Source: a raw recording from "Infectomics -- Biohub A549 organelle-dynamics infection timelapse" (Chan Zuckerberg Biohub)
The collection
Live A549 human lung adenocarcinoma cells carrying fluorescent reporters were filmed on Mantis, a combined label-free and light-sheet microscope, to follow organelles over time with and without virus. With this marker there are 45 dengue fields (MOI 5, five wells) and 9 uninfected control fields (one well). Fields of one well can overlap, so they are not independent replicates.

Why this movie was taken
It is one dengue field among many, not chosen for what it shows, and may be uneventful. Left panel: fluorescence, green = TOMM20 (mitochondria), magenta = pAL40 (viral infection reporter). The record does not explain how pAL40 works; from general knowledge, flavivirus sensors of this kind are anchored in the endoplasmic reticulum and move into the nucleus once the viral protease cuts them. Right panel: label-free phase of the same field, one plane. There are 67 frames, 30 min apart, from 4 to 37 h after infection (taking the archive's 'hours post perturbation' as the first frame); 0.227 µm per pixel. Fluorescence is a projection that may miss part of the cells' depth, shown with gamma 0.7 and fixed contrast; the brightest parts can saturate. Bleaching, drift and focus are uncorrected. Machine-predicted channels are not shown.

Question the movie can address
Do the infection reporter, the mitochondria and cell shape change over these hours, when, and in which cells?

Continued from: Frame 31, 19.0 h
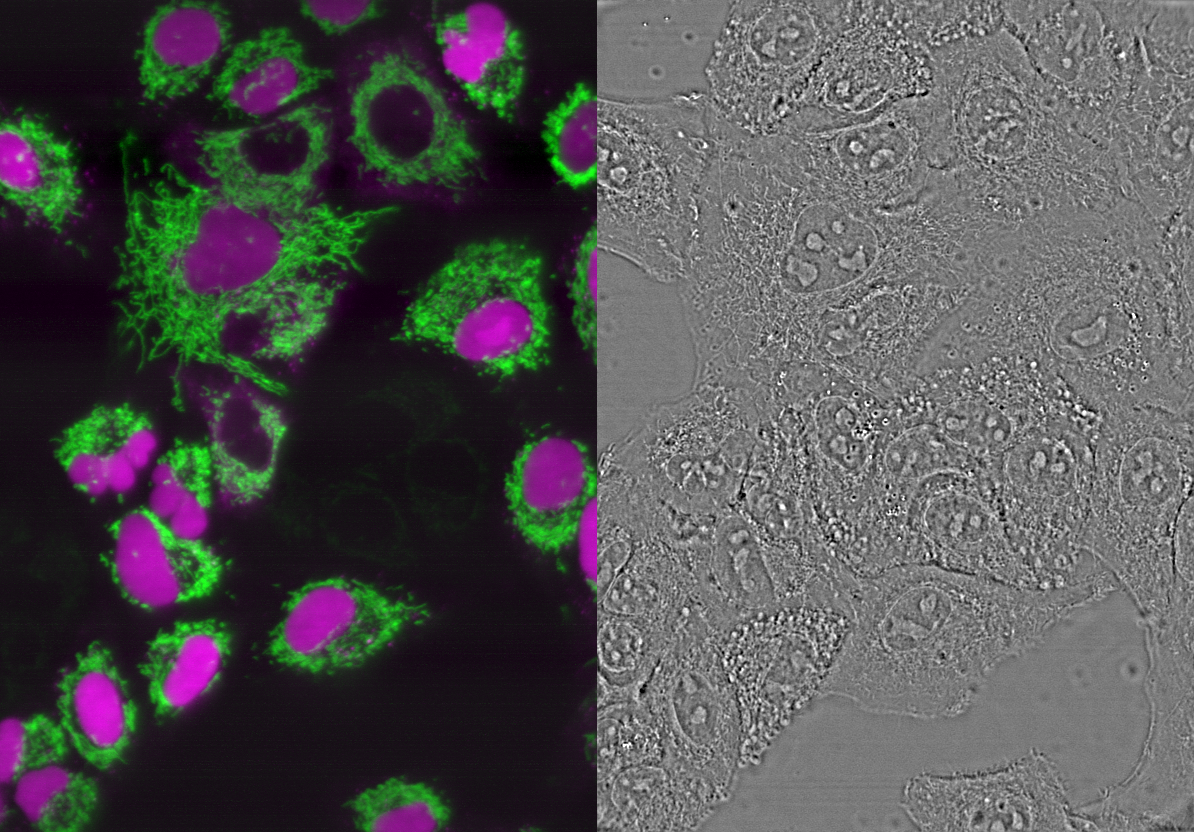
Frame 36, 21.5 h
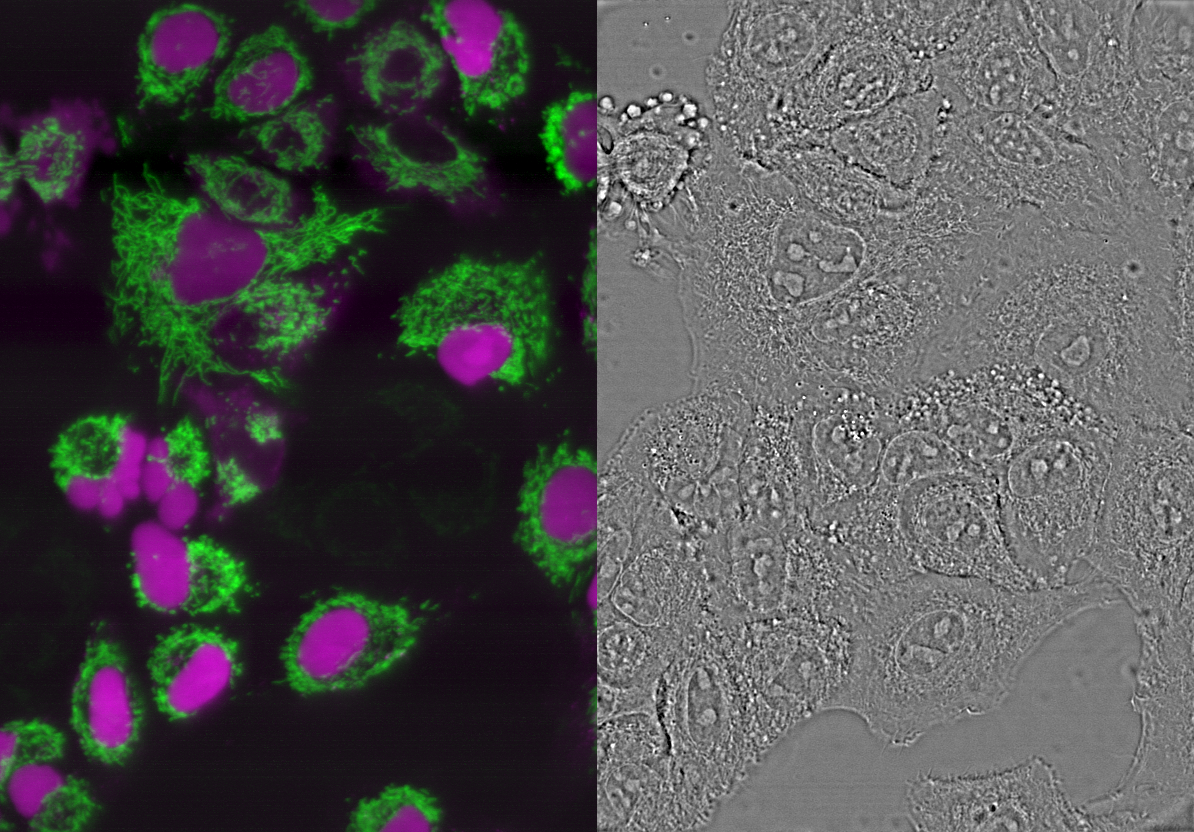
Two cells that had excluded pAL40 divide and provide an internal control for the reporter. The right-hand of the pair above the central cell rounds on retraction fibres at 19.5 h and becomes two cells by 20 h; its partner is dividing at 21 h and is two respreading cells by 21.5 h. All four daughters have largely dark nuclei, so mitotic mixing alone does not leave pAL40 in the nucleus. This favours a cleaved or otherwise mobile reporter in nuclei that refill after division, although unequal expression still matters.

The cell beneath the companion shows the clearest mitochondrial change so far: its perinuclear ring thins from 19.5 h and retracts into two clumps by 20-20.5 h. It stays flat with a nuclear outline, so this is not mitotic rounding; stress or virus-driven membrane remodelling is possible, but its nucleus stays dimmer than its reporter-bearing cytoplasm.

The left-edge positive cell loses its nuclear reporter at 21 h, then rounds and blebs heavily. A narrow TOMM20-labelled neck suggests cytokinesis, but apoptosis remains possible. The lobed daughters remain attached.

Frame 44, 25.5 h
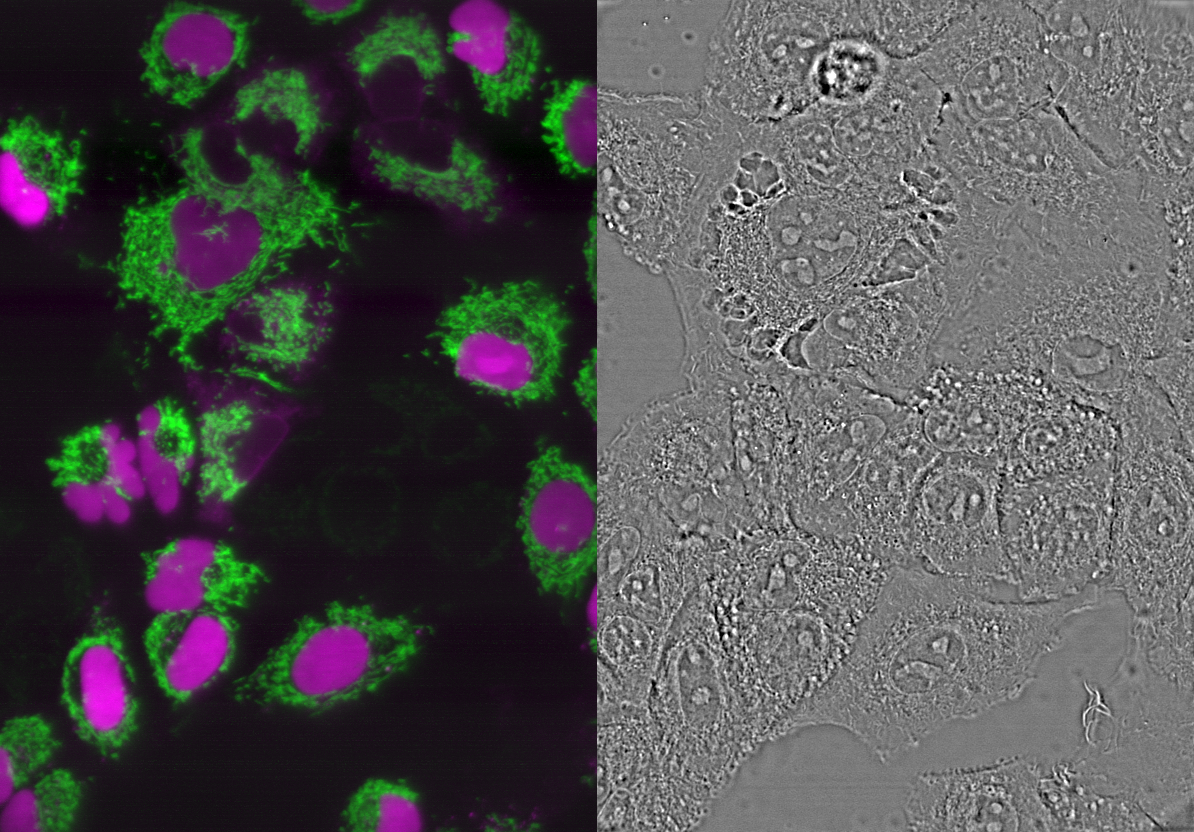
The first clear death claims a reporter-positive cell. Its nuclear pAL40 and mitochondria are present at 22 h, but by 22.5 h nearly all of both signals is gone and a refractile cluster of blebs stands among its attached neighbours, shrinking to a granular body by 25 h. Blebbing within half an hour fits apoptosis; membrane rupture would release the soluble reporter, though lifting out of the light sheet could also remove the signals. Its nucleus had filled from about 10 h, so it died some 12 h after reporter entry. Virus-induced death is plausible but unproven, since a cell also blebs into refractile remnants in an uninfected field.

The large central cell retracts more slowly. Its long mitochondrial threads draw in and look shorter, and by 25 h blister-like spaces ring its margin, probably vacuoles or gaps opening as it pulls from neighbours. Its long-indented nucleus keeps pAL40 and nucleoli, so it is stressed rather than dead.

A positive nucleus in the lower-left group, smoothly oval until 21.5 h, becomes bilobed by 23.5 h without dividing, so lobing does not always require a faulty mitosis. The left-edge cell had probably been dividing: by 22 h it is respreading with nuclear reporter restored. A nearly unlabelled cell rounds at 23.5 h and reflattens, probably dividing. The cell beneath the companion rebuilds its mitochondrial clumps into a band, so that change was reversible. The dark daughters still exclude pAL40.

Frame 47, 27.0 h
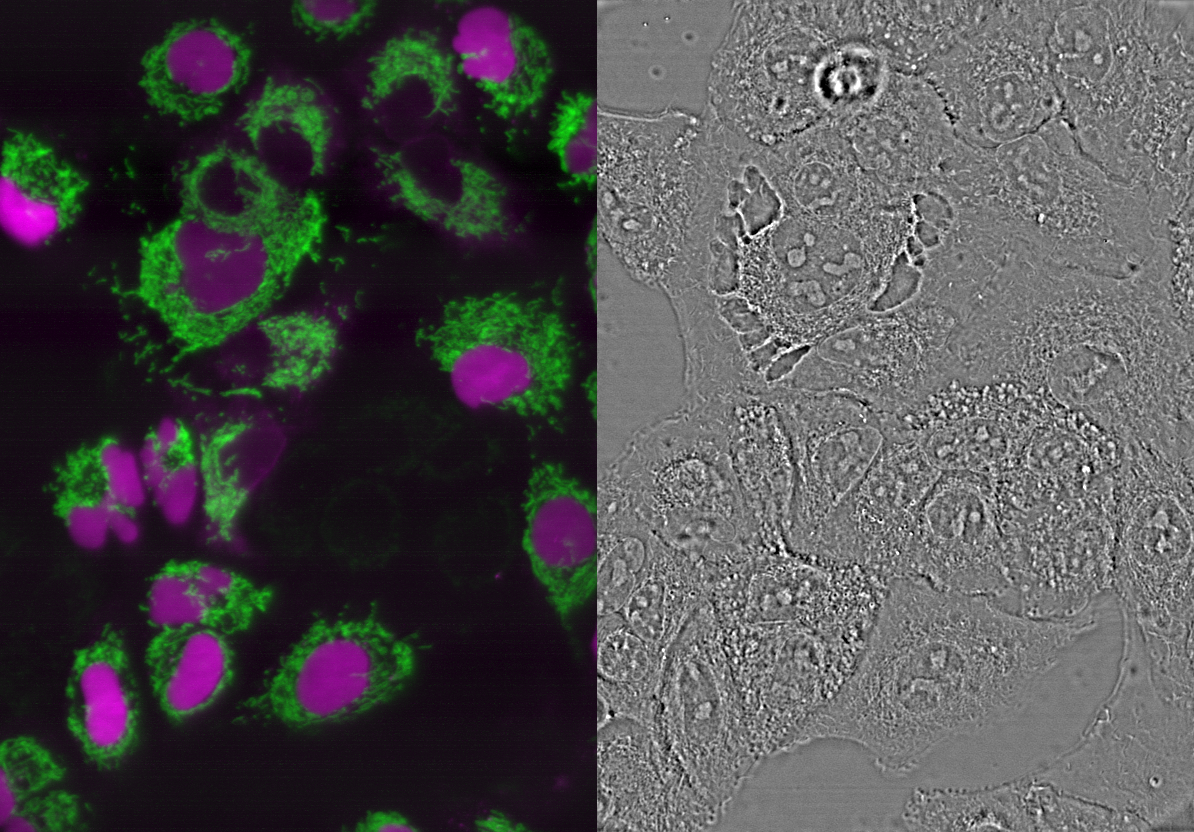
The central reporter-positive cell keeps contracting its cell body but is not dying. Its mitochondrial network condenses into a smoother, tighter belt around the notched nucleus, while the spaces at its margin become fewer and larger, as though neighbouring ones merged. Short, bright mitochondria now lie scattered beyond these spaces. They probably belong to this cell, since no adjoining cell has a bright network there, so thin cytoplasm may still extend outward. That favours vacuoles or openings within its own margin over simple gaps between cells, though ownership is uncertain. Whether infection or tension drives this is unresolved; pAL40 and nucleoli persist.

The dark daughter just above it changes differently: its mitochondria close from a crescent into a ring around a nucleus that still excludes pAL40, so rearrangement does not require nuclear reporter. The lobed daughters remain attached with extended mitochondria.

No further cell visibly dies or divides. A thin lamella advances into the lower gap from the right, showing that cells remain motile.

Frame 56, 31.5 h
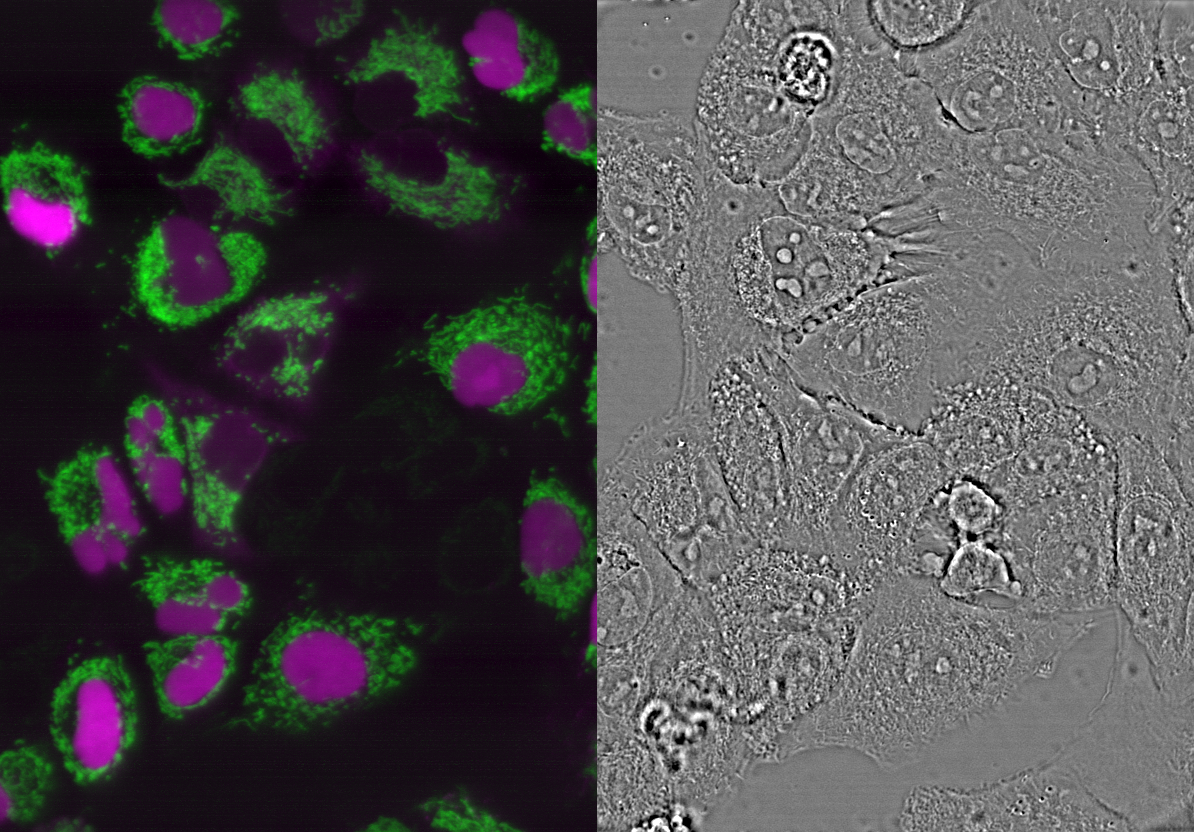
The central cell first recovers, then contracts abruptly. Its marginal spaces close by about 28.5 h while mitochondria stay packed around the nucleus. Between 31 and 31.5 h its mitochondrial tail collapses inward and retraction fibres remain, so the cell has probably lost adhesion or been pulled by actomyosin. Nuclear pAL40 and nucleoli persist, so death is not evident.

A foam of similar spaces opens in the bright upper-right positive cell from 28-28.5 h and subsides by 31-31.5 h. Its compartments lie between nucleus and cell border with mitochondria squeezed among them, so they are probably reversible cytoplasmic vacuoles. Reporter-positive cells in other dengue wells develop the same foam, while three uninfected fields show no comparable rings, which makes infection stress a likely cause. Zika virus, a relative, vacuolates cells through ER swelling [PMC7508361]; whether these vacuoles come from the ER is unknown.

Division continues. The upper-left positive cell disperses its reporter at 28 h, and two positive nuclei stand there by 28.5 h. A nearly unlabelled cell shows a metaphase plate at 31 h and is in cytokinesis by 31.5 h.

The undivided bilobed nucleus below pinches until a side lobe looks almost separate by 29.5-30.5 h. The dark daughter reopens its mitochondrial ring without gaining nuclear reporter. Refractile debris crosses the lower-left group from 28 h, but the labelled cells beneath persist, so it cannot count as their death.

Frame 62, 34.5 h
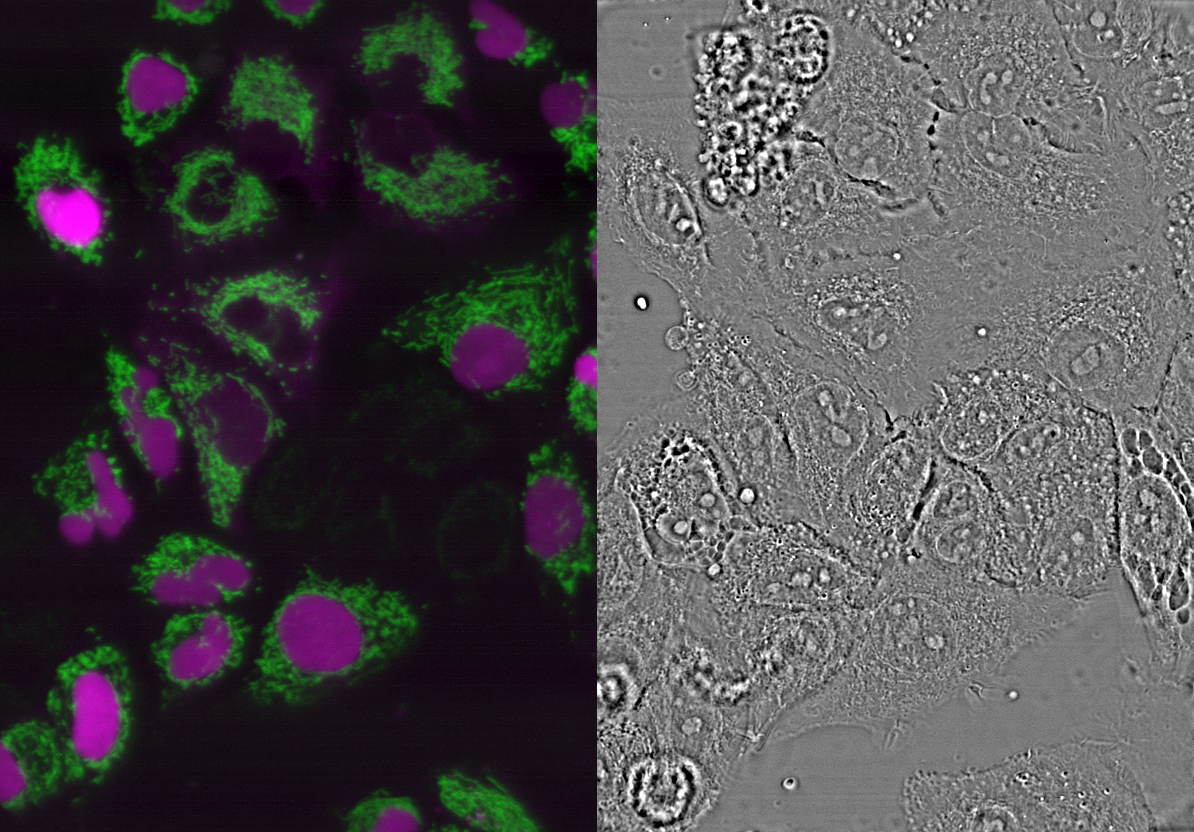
The central reporter-positive cell dies: its collapse at 31.5 h, which I read as lost adhesion, was probably the start of death. By 32 h it has broken into a cluster of blebs and lost its bright nuclear pAL40 and mitochondrial network, with only faint specks of both markers left. This speed and blebbing fit apoptosis, with membrane rupture or lifting from the light sheet removing the signal. The remains drift onto the upper-left cell, which survives beneath them with nuclear reporter and mitochondria intact.

The cell beneath the companion finally shifts its reporter. Earlier its nucleus was only about half to two-thirds as bright as its cytoplasm; by 32.5 h the nucleus is the brighter, at about 1.4 times, and the nuclear rim has faded. Nuclear signal itself barely changes while the cytoplasmic signal falls, so late cleavage of ER-anchored pAL40 is likely, but loss of the ER-held form could contribute.

Both visible deaths have now struck positive cells, consistent with viral killing, but most positive cells survive and two deaths cannot establish a link. Vacuole-like spaces open around a lobed daughter from 33 h and the right-hand edge cell from about 33.5 h; both keep nuclear reporter. Such spaces preceded the central cell's death but were reversible in another cell, so they may mark stress.

The dark daughter again closes its mitochondrial ring, and the companion's clumps join around a dark nucleus. The unlabelled daughters respread.

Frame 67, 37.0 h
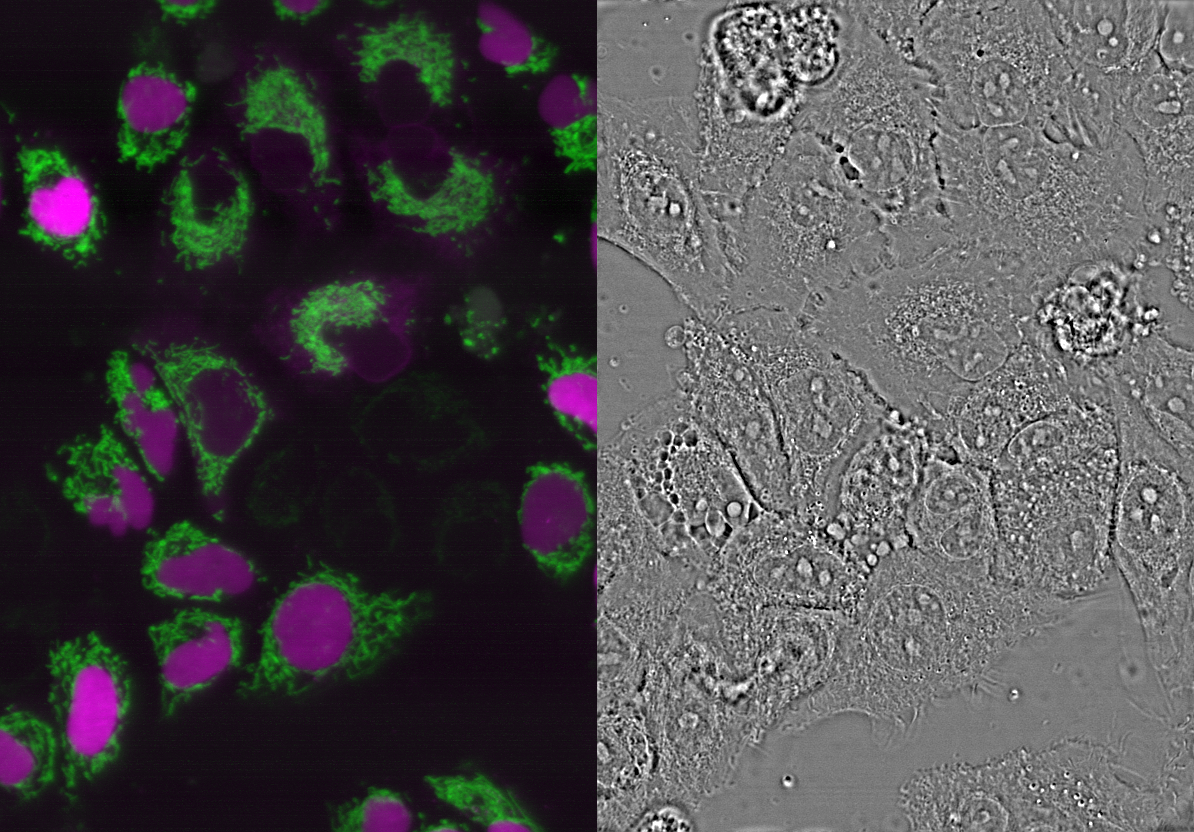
A third reporter-positive cell dies, with the clearest apoptotic sequence so far. At 34.5 h the right-hand neighbour is flat, with threadlike mitochondria and an intact nucleus; by 35 h it is a blebbing ball, its mitochondria are fragmented and its pAL40 is packed into two small bodies, as expected of nuclear condensation and breakup. The reporter vanishes by 35.5 h, probably through membrane leakage, while TOMM20 lingers as fading clumps. Mitochondrial damage therefore appears with collapse, some 25 h after nuclear entry. All three visible deaths hit positive cells, which strengthens but does not prove a viral cause.

The vacuole-like marginal spaces look unreliable as a death warning: none preceded this collapse, and the right-hand edge cell's spaces close by 37 h, though the lobed daughter's persist.

The cell beneath the companion completes its late switch: by 37 h its nucleus is nearly twice as bright as its dim cytoplasm, while its mitochondria again encircle it. The cells that remain dark survive with shifting mitochondrial crescents, an arrangement also common in uninfected fields. Faint pAL40 outlines some of their nuclei, consistent with uncleaved ER-anchored reporter, so absent expression is less likely there. A nearly unlabelled cell blebs at 37 h; its fate is unknown.

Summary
These A549 cells kept proliferating while the pAL40 reporter moved into many nuclei, and a few reporter-positive cells later died. If pAL40 works like related sensors, dengue protease cuts it from the ER and frees it to enter the nucleus. At 4 h most nuclei were dark, though some already held signal. Nuclear pAL40 rose cell by cell, clearly from about 8 h and from 6.5 h in one cell. The large central cell and its right-hand neighbour began together at 8.5-9 h without dividing and levelled off at about 14 h; slower cells filled until about 18 h, and the cell beneath the companion switched only at about 31-32 h. Positive cells still divided (about 9.5-10, 17-18 and 28 h): the reporter dispersed at mitosis and quickly returned to daughter nuclei. Two dark cells divided at 19.5-21.5 h, yet their daughters stayed largely dark. Mitochondria mostly remained threadlike, drawing in or opening out reversibly. From 25 h several positive cells formed vacuole-like spaces. Three positive cells collapsed, at about 22.5, 31.5-32 and 35 h, the last with blebbing, mitochondrial fragmentation and reporter condensation. Most positive cells were still attached at 37 h.

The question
Largely answered for the reporter. It changes mainly between 8 and 18 h (compare 4, 11 and 19 h), matching a comparable sensor that entered nuclei from about 8 h and reached half its maximum near 14 h of dengue infection [PMC9640912]. Two other dengue fields fill similarly, whereas two uninfected fields scored the same way keep almost all nuclei dark, so infection is the likely cause. Some neighbours still remain dark at 37 h. Mitochondria and shape change in positive and dark cells alike, and mitosis explains much of the rounding. Clear, lasting mitochondrial fragmentation appears only at death, about 12-25 h after nuclear entry, although dengue protease can cut mitofusins in A549 cells [PMC4696832]. Three deaths, all in positive cells, suggest but cannot establish viral killing, because cells occasionally die in control fields too. There is no independent infection stain, and barely labelled cells cannot be scored.

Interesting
1. One cell switched about a day late. Its nucleus was about half as bright as its cytoplasm at 17.5 h but nearly twice as bright at 37 h, chiefly because cytoplasmic reporter faded. Late secondary infection or slow replication could explain it (moderate confidence). Test: stain NS3 and double-stranded RNA in late and dark cells, and block viral spread after the first cycle.

2. Positive nuclei became lobed in two ways: at re-formation after division (10.5-11 h and 18 h), and in a cell that did not divide, from about 23 h. Missegregation could explain the first but not the second. Zika virus makes nuclei kidney-shaped [PMC7354628]; a dengue link here is speculative. Test: label histone H2B and lamin, and compare nuclear shape with controls.

3. Vacuole-like foam formed around several positive cells and often closed again, preceding only one of the three deaths. The same foam appears in other dengue fields but not in three uninfected ones, so it is probably infection-related stress; its source is unknown. Test: image ER, lysosome and membrane markers in three dimensions.

